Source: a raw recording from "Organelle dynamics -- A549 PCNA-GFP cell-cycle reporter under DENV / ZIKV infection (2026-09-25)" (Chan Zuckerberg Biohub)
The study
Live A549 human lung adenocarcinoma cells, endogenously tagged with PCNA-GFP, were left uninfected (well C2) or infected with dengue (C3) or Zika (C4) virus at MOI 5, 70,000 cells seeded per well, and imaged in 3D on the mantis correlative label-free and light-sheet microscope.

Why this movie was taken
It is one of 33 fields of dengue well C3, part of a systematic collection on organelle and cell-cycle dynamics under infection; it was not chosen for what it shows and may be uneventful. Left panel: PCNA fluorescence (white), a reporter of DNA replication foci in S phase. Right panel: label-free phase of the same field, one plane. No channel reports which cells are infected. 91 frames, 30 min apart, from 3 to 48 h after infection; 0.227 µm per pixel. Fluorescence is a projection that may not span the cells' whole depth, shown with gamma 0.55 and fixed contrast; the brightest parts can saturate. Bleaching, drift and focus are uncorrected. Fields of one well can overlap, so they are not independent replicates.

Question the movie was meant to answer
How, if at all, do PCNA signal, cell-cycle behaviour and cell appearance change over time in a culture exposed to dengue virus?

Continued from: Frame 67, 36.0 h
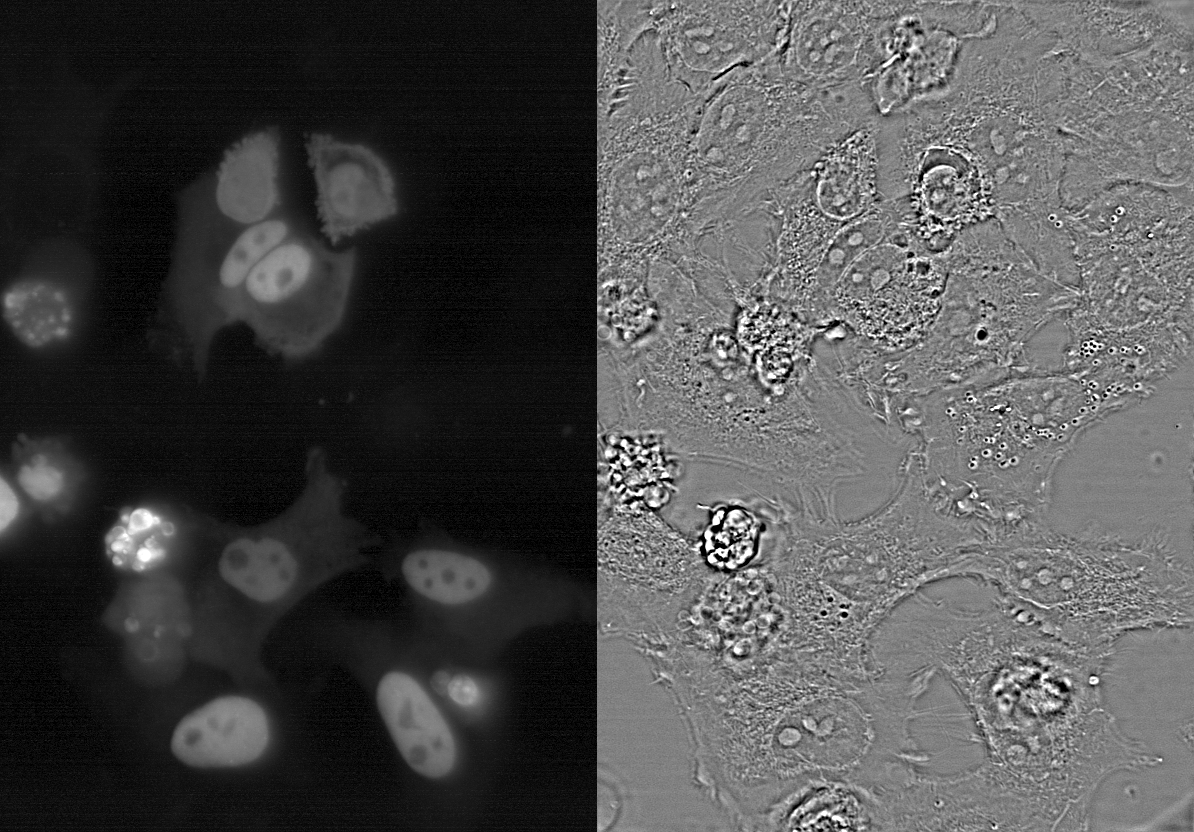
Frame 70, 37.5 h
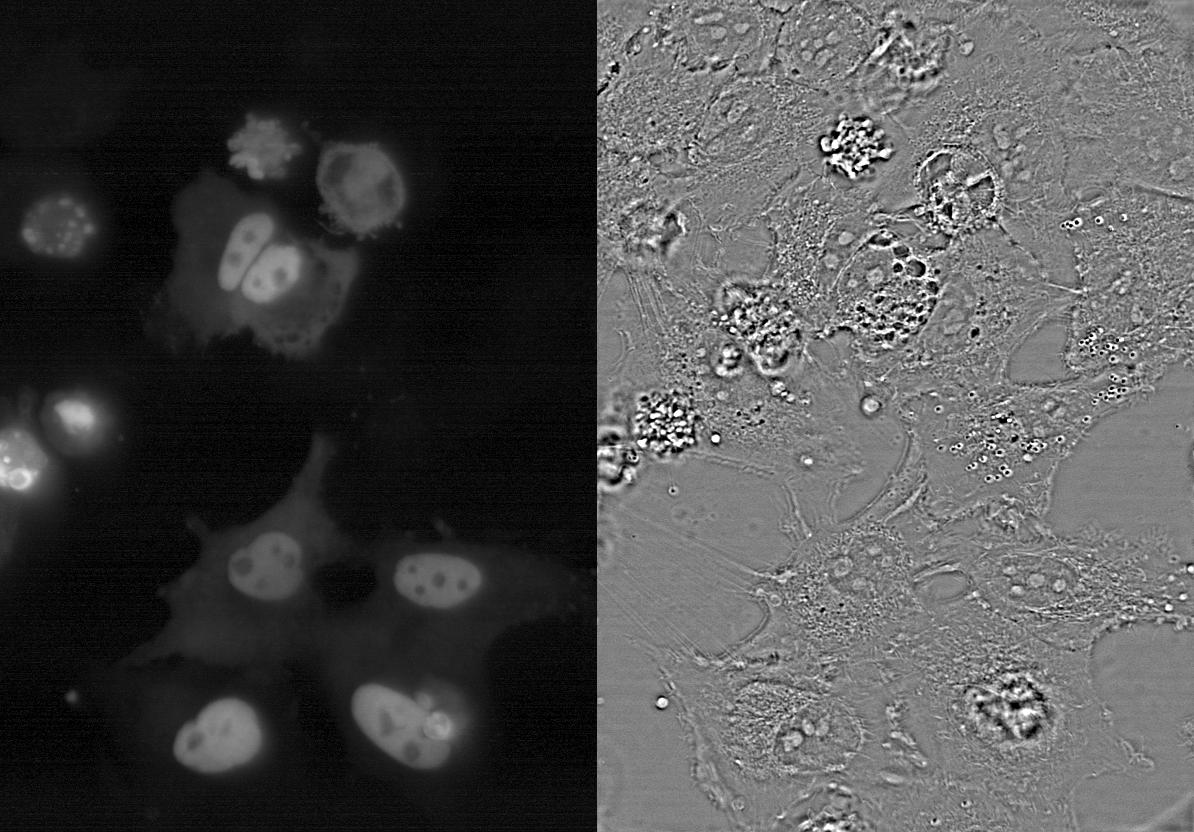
One 18 h daughter dies and its sister deteriorates, so the partial recovery I noted at 36.0 h did not last. The smooth-nucleus daughter contracts into a blebbed cluster by 36.5 h, and its nuclear PCNA loses its outline, which fits apoptosis. In the sister, the crescent vacuole gives way to several large vacuoles pressing on the nucleus, and the cell rounds by 37.5 h without clear PCNA clumping.

Below them, the cell with the brighter of two adjacent nuclei develops large perinuclear vacuoles from 36.5 h while its nucleus stays intact. This resembles the lowest cell's survivable vacuolation, so the outcome is open.

Untagged cells still enter mitosis. One at the upper left begins rounding at 36.5 h, is a sphere on long retraction fibres at 37.0 h, and is flat again by 37.5 h, so it probably divided. Cycling has therefore not stopped throughout the culture.

At the left edge, the tagged cell that had recently finished replicating retracts abruptly between 37.0 and 37.5 h. Its smooth nucleus leaves view and retraction fibres remain; the bright and dim corpses were probably dragged with it. Detachment or early death fits, but its fate is out of view. The elongated cell extends a lamella into the vacated space. The undivided survivor's nucleus now abuts the corpse, consistent with engulfment but not proof. No intact tagged nucleus shows clear replication foci.

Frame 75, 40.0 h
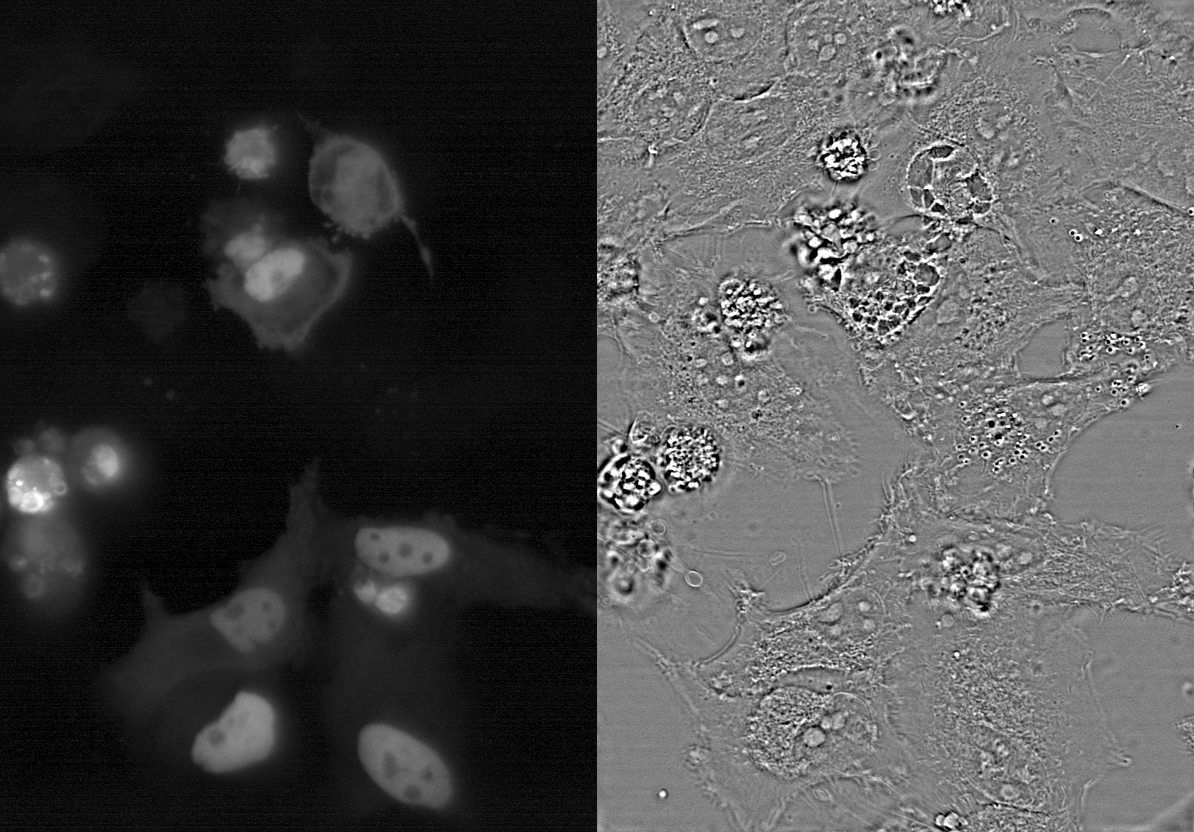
Another tagged cell dies while its vacuolated neighbour survives. The cell with the slimmer of the two adjacent nuclei stays spread, with smooth, focus-free PCNA, until 39.0 h. By 39.5 h its cytoplasm has contracted into a blebbed cluster and its nucleus has shrunk and dimmed, which fits apoptosis outside S phase. The neighbour is still attached at 40.0 h with a whole nucleus, though vacuoles now fill its cytoplasm like foam. Vacuolation therefore did not mark which of the two would die first.

The remaining 18 h daughter, rounded at 37.5 h, spreads again by 38.5 h and draws out a thin tail at 40.0 h despite its large vacuoles, so its deterioration was not terminal.

The corpse leaves the undivided survivor by 38.0 h and ends beside the next cell's nucleus, which weakens my engulfment reading; surface attachment fits better. The survivor is now at least 14.5 h without foci or division. No intact tagged nucleus resumes clear replication.

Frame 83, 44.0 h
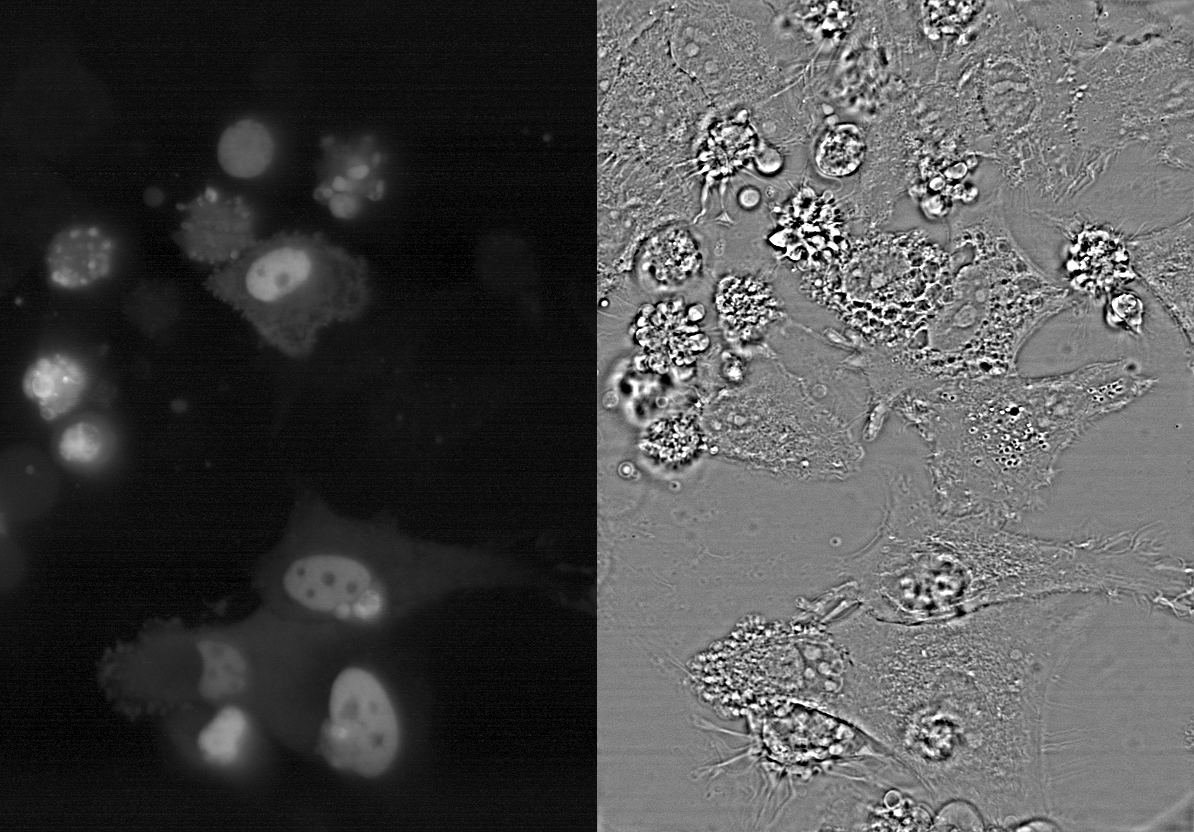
Death now reaches cells that had recovered earlier, while untagged cells still divide. At 41.0 h an untagged cell above the gap is drawn out on retraction fibres with a waist and two separated dense bands, as in late anaphase, and is flat by 41.5 h. At the top, another shows a metaphase plate at 42.5 h, is two cells at 43.0 h and has two flat nuclei by 43.5 h. Mitosis therefore still succeeds beside dying cells.

The remaining 18 h daughter withdraws its tail, contracts into blebs by 42.5 h, and has PCNA in separate globules by 43.5 h, which fits apoptosis. Between 42.5 and 43.0 h the lowest cell, whose vacuolation I called survivable, abruptly contracts onto retraction fibres; its nucleus shrinks and brightens but stays in one piece, so this is probably early death with compaction. The dimmer cell beside it blebs along its retracting margin and its nucleus becomes indented, yet it remains partly spread.

Several untagged cells also become blebbed clusters. The foamy upper cell stays attached with an intact nucleus, and an untagged neighbour is now foamy too. The sister daughter's older corpse rounds into a smooth sphere of diffuse PCNA, suggesting secondary necrosis.

A corpse arriving at 40.5 h rests against the lower-right survivor, undivided and focus-free for at least 18.5 h. No intact tagged nucleus shows replication foci. Shared infection stress is plausible, but this field alone cannot distinguish dengue from culture deterioration.

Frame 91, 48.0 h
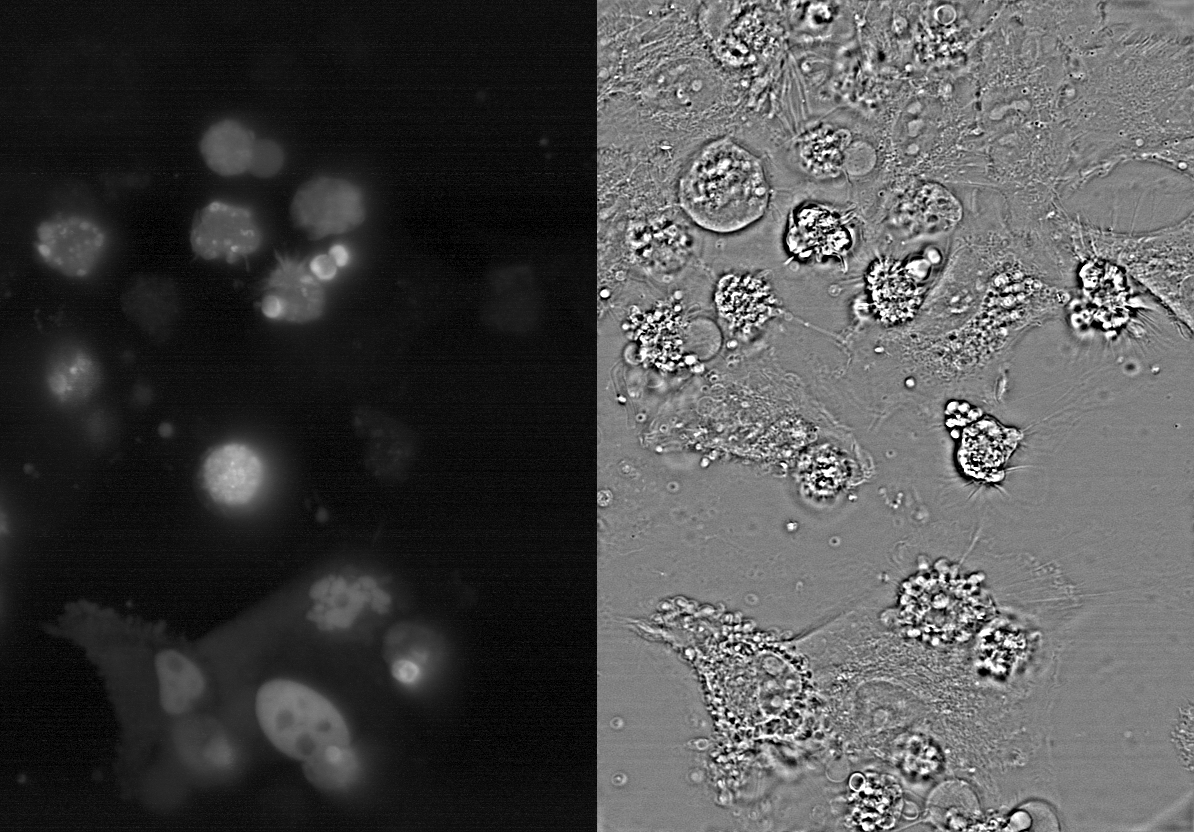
Death now takes most of the remaining tagged cells, leaving two intact tagged nuclei, both smooth and free of clear PCNA foci. The foamy upper cell keeps its nucleus until 46.0 h, begins collapsing at 46.5 h, and is a blebbed body with PCNA globules by 47.5 h, so its vacuolation was not lastingly survivable. It had been focus-free since 3.0 h, so it never entered S. The elongated cell is spread at 47.5 h but a blebbed cluster with lobed PCNA at 48.0 h, an abrupt contraction that fits apoptosis.

The lowest cell's compact nucleus loses PCNA into a diffuse, swelling pool by 45.5 h and then fades, suggesting membrane failure without visible nuclear fragmentation. A bright, granular round body drifts in; it is probably a detached dying cell, and its granules are not evidence of replication.

The dimmer cell, a daughter of the 10.5 h division, extends a process despite blebbing and still has no foci after about 37 h in G1. The lower-right survivor remains undivided at least 22.5 h after losing foci, consistent with arrest. Among tagged cells, early replication and division thus gave way to arrest and widespread death, while untagged cells divided as late as 43.0 h. Tagged cells in three uninfected fields kept replicating and dividing to 48 h, so culture conditions alone are an unlikely explanation, but only infection markers could show which cells here were infected.

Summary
PCNA clamps DNA polymerases to DNA, so its nuclear foci mark active replication; its even nuclear signal marks G1 or G2. At first these unsynchronised A549 cells cycled normally. From 3 to 10.5 h several nuclei entered S phase, and fine foci coarsened as replication moved to later chromatin. Tagged cells divided by 9.5, 10.5 and 18.0 h, after G2 phases of about two hours or less.

Tagged cells then stopped cycling. No S entry was seen after 10.5 h. One cell collapsed at 21.5–22.5 h, its phase uncertain; one died in clear S phase at 25.0–25.5 h; one died probably from G2 at 31.5 h. The last foci in an intact tagged nucleus, at the left edge, faded by about 35 h. Blebbing, vacuolation and death spread, mostly with an apoptosis-like order of contraction, blebbing and nuclear breakup. Several corpses swelled and lost PCNA, consistent with secondary necrosis. By 48.0 h only two intact tagged nuclei remained, both without foci. Untagged cells died too, yet others divided as late as 43.0 h.

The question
The movie answers it partly. It shows the change over time: replication foci at 3.0 and 19.0 h, an S-phase cell collapsed into PCNA-bright clumps at 25.5 h, no clear foci in intact tagged nuclei at 36.0 h, and widespread blebbed or swollen bodies at 48.0 h. Division stopped in tagged cells after 18.0 h but not in the whole field: an untagged cell had a metaphase plate at 42.5 h and was two cells at 43.0 h.

Other fields point to infection. In three uninfected fields, tagged cells kept replicating and dividing to 48 h and no tagged nucleus was seen to collapse. Two other fields of the dengue well also had collapsing cells; in one, two replicating cells collapsed at 19–20.5 h. In the other, some tagged cells still replicated at 48 h, so the loss of S phase is not universal. Light exposure or culture decline alone is therefore unlikely, but one well per condition, possibly overlapping fields and unmarked infection leave dengue's role in any given cell unproven.

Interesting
1. Tagged cells stopped in G1 as well as after replication. None of the six daughters re-entered S: those of 9.5 and 10.5 h stayed focus-free for about 23 to 37 h, and one older cell for 43 h, whereas four uninfected daughters entered S 6.5–10.5 h after division. The lower-right survivor stayed undivided 22.5 h after losing its foci, against G2s of 1.5–5 h in uninfected cells. Arrest is likely, though DNA content was not measured. Test with p21, cyclin B1, γH2AX and viral antigen.

2. Neighbours in one field had opposite fates. Untagged cells completed mitosis beside dying cells at 42.5–43.0 h. They may have escaped infection or tolerated it. Test by staining viral envelope or NS3 after the last frame and matching it to each tracked cell.

3. The 18 h daughters recovered abnormally, and vacuolation was a poor guide to fate. Their PCNA stayed weakly nuclear for hours and both died, whereas earlier and uninfected daughters regained nuclear PCNA sooner; this is one sister pair, so confidence is low. The lowest cell's foam cleared by 36.0 h before it collapsed at 43.0 h, and another vacuolated cell outlived its smooth neighbour by about seven hours. Test with an import reporter, ER and endolysosome markers and caspase reporters.

